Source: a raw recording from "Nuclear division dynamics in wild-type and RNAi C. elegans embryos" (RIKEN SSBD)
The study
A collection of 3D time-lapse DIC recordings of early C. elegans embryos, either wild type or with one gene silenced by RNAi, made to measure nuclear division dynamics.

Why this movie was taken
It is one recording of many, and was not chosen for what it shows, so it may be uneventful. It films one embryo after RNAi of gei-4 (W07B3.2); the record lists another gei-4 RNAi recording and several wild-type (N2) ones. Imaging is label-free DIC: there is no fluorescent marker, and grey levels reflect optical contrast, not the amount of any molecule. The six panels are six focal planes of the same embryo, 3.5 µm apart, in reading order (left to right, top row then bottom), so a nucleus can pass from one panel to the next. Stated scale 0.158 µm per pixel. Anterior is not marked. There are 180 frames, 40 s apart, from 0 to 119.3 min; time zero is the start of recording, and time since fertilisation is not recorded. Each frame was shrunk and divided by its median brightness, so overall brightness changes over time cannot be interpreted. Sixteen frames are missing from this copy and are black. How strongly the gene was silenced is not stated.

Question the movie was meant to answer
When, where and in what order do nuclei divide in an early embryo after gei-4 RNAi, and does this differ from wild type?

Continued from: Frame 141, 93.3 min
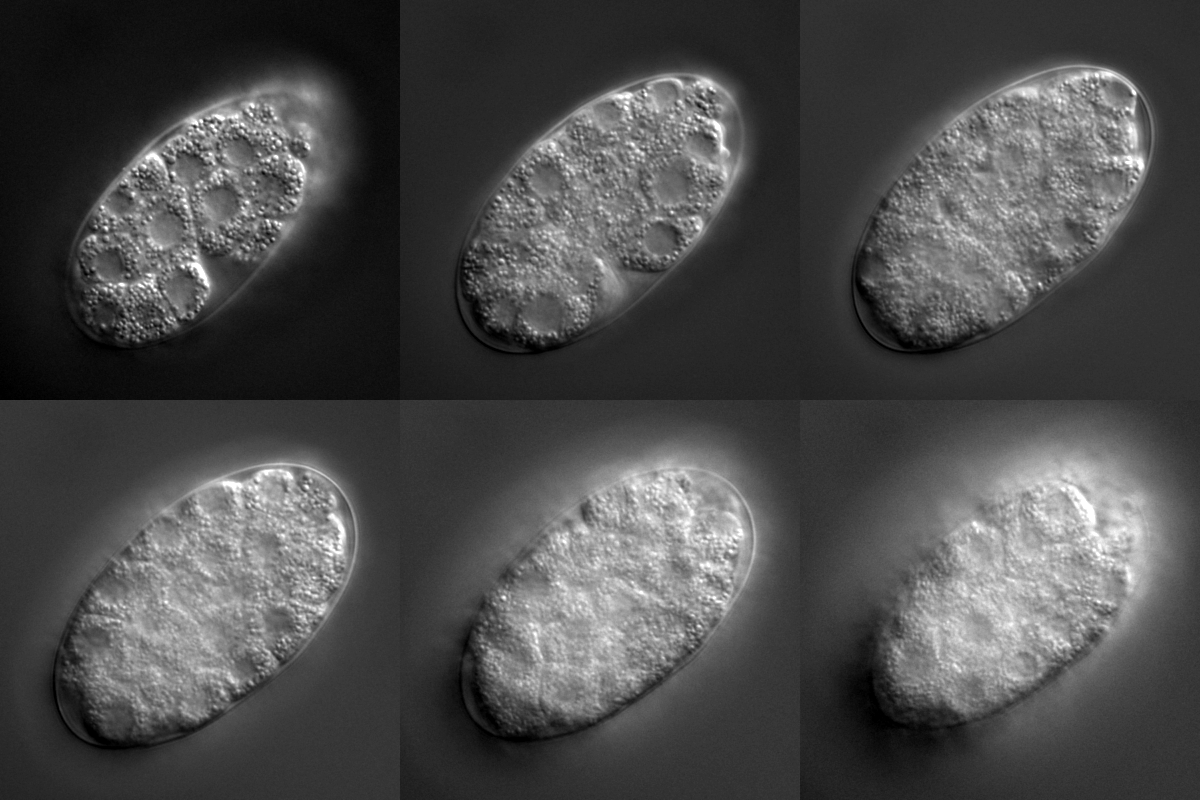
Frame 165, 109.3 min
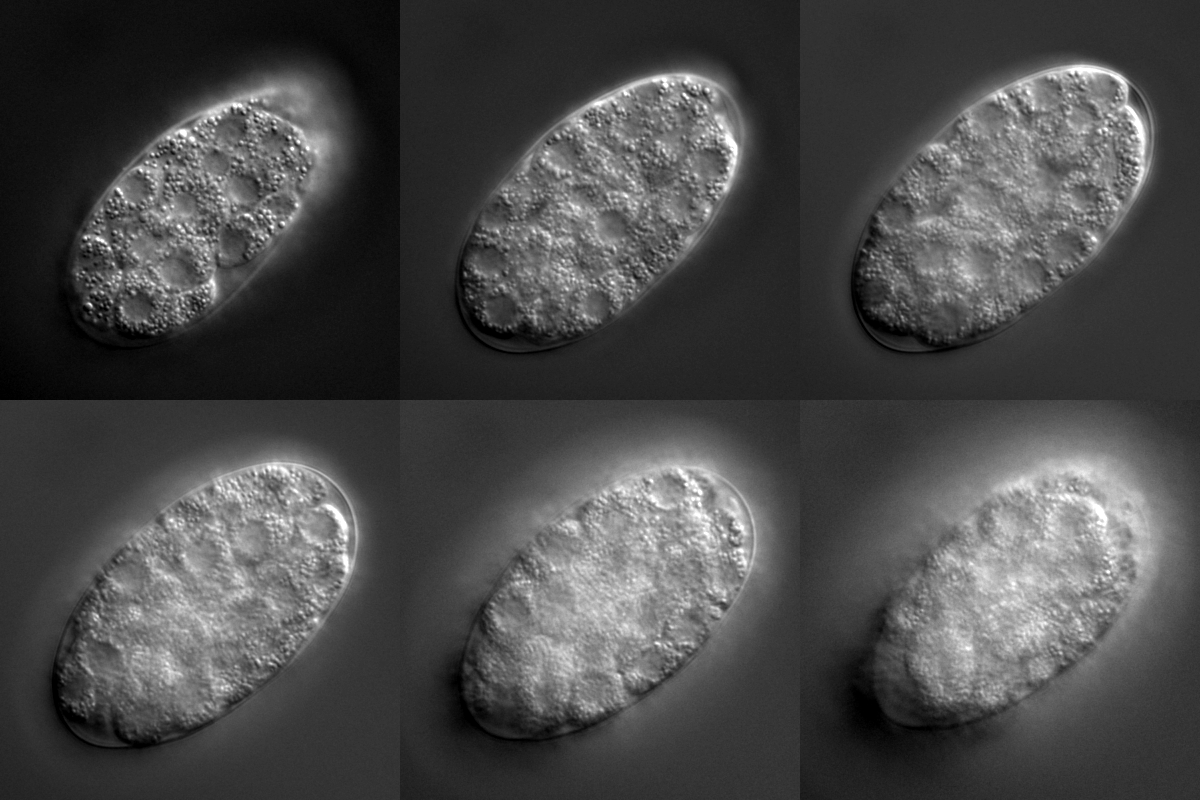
A further round of division runs through the large ventral cells, probably the MS granddaughters, while one of P3's daughters also divides and the surface cleft closes. Just anterior of the cleft, nuclei sharp at 93.3 min become stretched or lost by about 96–97 min as their cells round. By 101.3–104.0 min, smaller cells with distinct nuclei occupy the area. About 24 min after the MSa and MSp divisions, this fits an MS 4-to-8 step, although individual spindles and furrows are unresolved.

Of the two P3-derived cells, the more posterior one loses its round nucleus at about 98 min and carries a stretched clear zone at 98.7–100.0 min. Two separate smaller nuclei then lie at its place. The one bordering the cleft keeps a large nucleus throughout. D dividing before slower-cycling P4 would fit, so they are probably D and P4 respectively.

The cleft persists at 98.6 min, closes in the second plane by 101.3 min and narrows to a superficial notch by 109.3 min, probably because dividing neighbours spread and re-adhere over internalised cells. Completion of the Ea and Ep divisions remains unconfirmed: smaller nuclei appear in the interior by about 100 min but cannot be assigned through the yolk scatter. Many peripheral cells are now in interphase, with no clear gei-4 defect.

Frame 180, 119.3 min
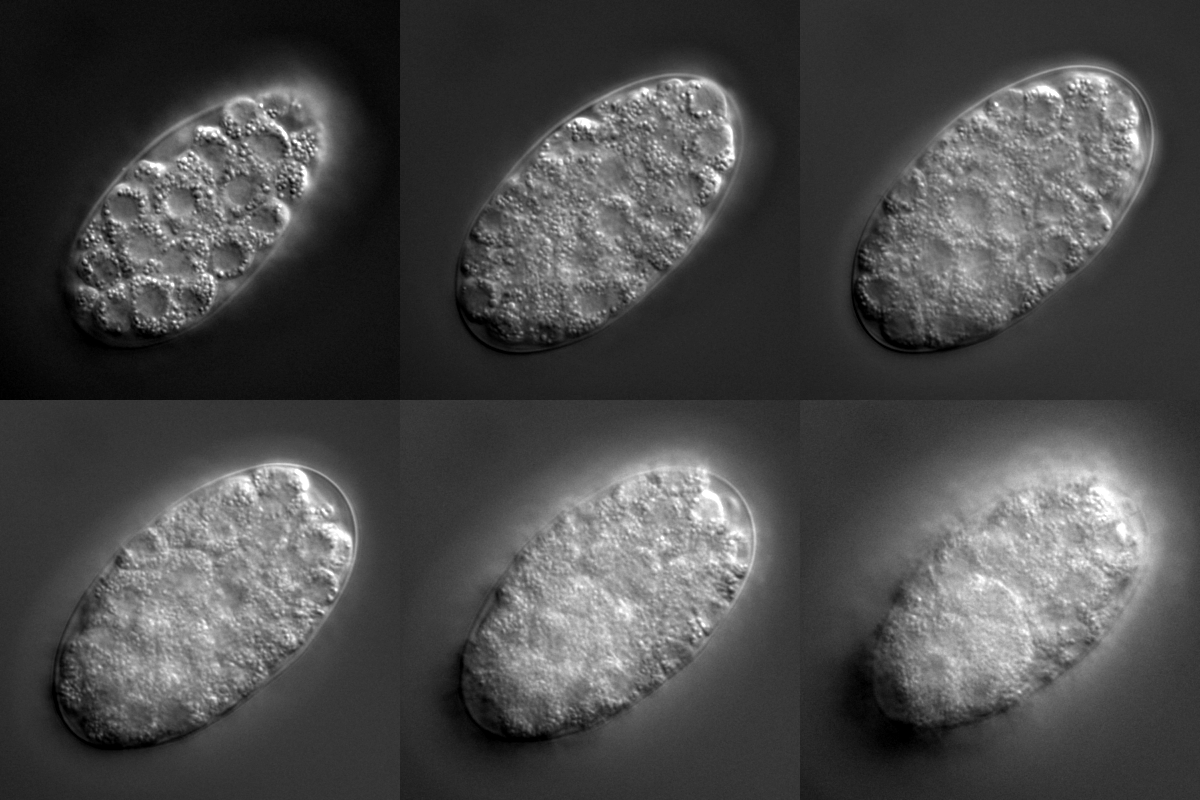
The AB lineage is probably going through its sixth division, about 26 min after the fifth. Peripheral nuclei were still distinct at 109.3–110.6 min. Between 112.6 and 116.0 min many blurred or vanished as their cells rounded and turned the flanks knobbly, as expected of mitotic entry and furrowing. By 119.3 min scalloped cells in the shallowest plane have sharp nuclei, so these are in interphase. Few nuclei are distinct in the deeper planes, however, so the round is not shown to be complete. Spindles and a count are not resolved, and other lineages may contribute.

Posteriorly, the cell bordering the notch, probably P4, keeps its large nucleus until about 113 min and has lost it by 117 min, so it may have divided or been displaced. The ventral notch is no longer distinct, consistent with neighbours re-adhering over internalised cells. A rounded, granular mass becomes bounded in the deepest plane after 116.0 min. In this roughly ventral view that plane lies toward the dorsal side, where C's descendants were, so it is more likely one or more of them than internalised gut precursors, but yolk scatter prevents identification.

The recording ends with no clear gei-4 defect. GEX-3-dependent epidermal enclosure normally comes later, so it is untested here.

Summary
The embryo divided without growing, partitioning its yolky cytoplasm among lineages with different cell-cycle clocks. Nuclear outlines disappeared, probably at envelope breakdown, and smooth nuclei reformed after division, while furrows, probably actomyosin-driven, separated the cells. The egg cleaved unequally by about 6 min into probable AB and P1. AB entered mitosis at about 16 min and P1 about 2 min later, giving a rhomboid four-cell embryo by 24.7 min. ABa and ABp divided together from about 29 min with a shared skew, followed by EMS (by 34.7 min) and P2 (by 38.7 min).

The embryo then rolled inside its shell. Later AB rounds began at about 43, 60–61, 86 and 112–113 min, with the other lineages on their own schedules. Ea and Ep, followed from E's division at about 53 min, sank beneath shallower cells from about 80 min and entered mitosis at 91–93 min. A surface cleft then closed by 109 min, consistent with gastrulation. By 119.3 min the ventral surface held many small interphase cells. Anterior–posterior identity and lineage names are inferred from geometry and order.

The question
The movie answers this partly. Division order is clear through eight cells: P0, AB, P1, ABa with ABp, EMS, then P2. The best evidence lies at 4–6, 16–20, 28–34.7 and 36.7–38.7 min. Next came MS, E and C (51–55 min), AB with P3 (61–64), MSa and MSp (72), probably C's daughters (80), AB (86), Ea and Ep (91–93), the MS granddaughters (96) and probably D (98–100). Daughter-cell positions are clear early, but spindle axes are mostly inferred because chromosomes are unresolved. Later rounds are approximate because cells overlap, yolk scatters light and some frames are missing.

I saw no clear departure from wild-type order, geometry or timing. From AB's skewed division to the burst of shape change at its fifth round took about 71 min here, about 74 min in the other gei-4 recording and roughly 70–78 min in two wild-type ones, where rounds were timed by such bursts rather than by tracing cells. So few embryos, with unknown silencing, cannot exclude subtle effects or show that gei-4 is dispensable.

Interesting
1. The AB cycle lengthened from about 13 to 14–15, 17 and then 25 min, with about 26 min before the sixth round. Wild-type recordings lengthen similarly, so this is not a gei-4 effect. In other work, cycle length scales with falling cell size, possibly through nuclear-to-cell volume ratio (PMC4309120); depletion of maternal factors is another possibility. I am confident of the trend but not of a plateau. Histone–GFP tracking with altered egg size or ploidy would test it.

2. Ea and Ep waited about 40 min between E's mitosis and their own, whereas MSa and MSp took about 21 min. Wild-type values are about 42 and 22–24 min, and the delay depends on WEE-1.1 (PMC4152275), so the E-specific clock and ingression appear intact after gei-4 RNAi. I am fairly confident of the times and less so of completed ingression, because membranes inside are hidden. A membrane marker with an end-1 reporter would confirm it.

3. Cells rolled together around the long axis, mainly at 38–41 min. Compression is the likely cause, but chiral cortical flow could bias the direction. The roll is clear and its cause uncertain. Imaging uncompressed embryos, with or without RhoA-pathway disruption, would separate these.

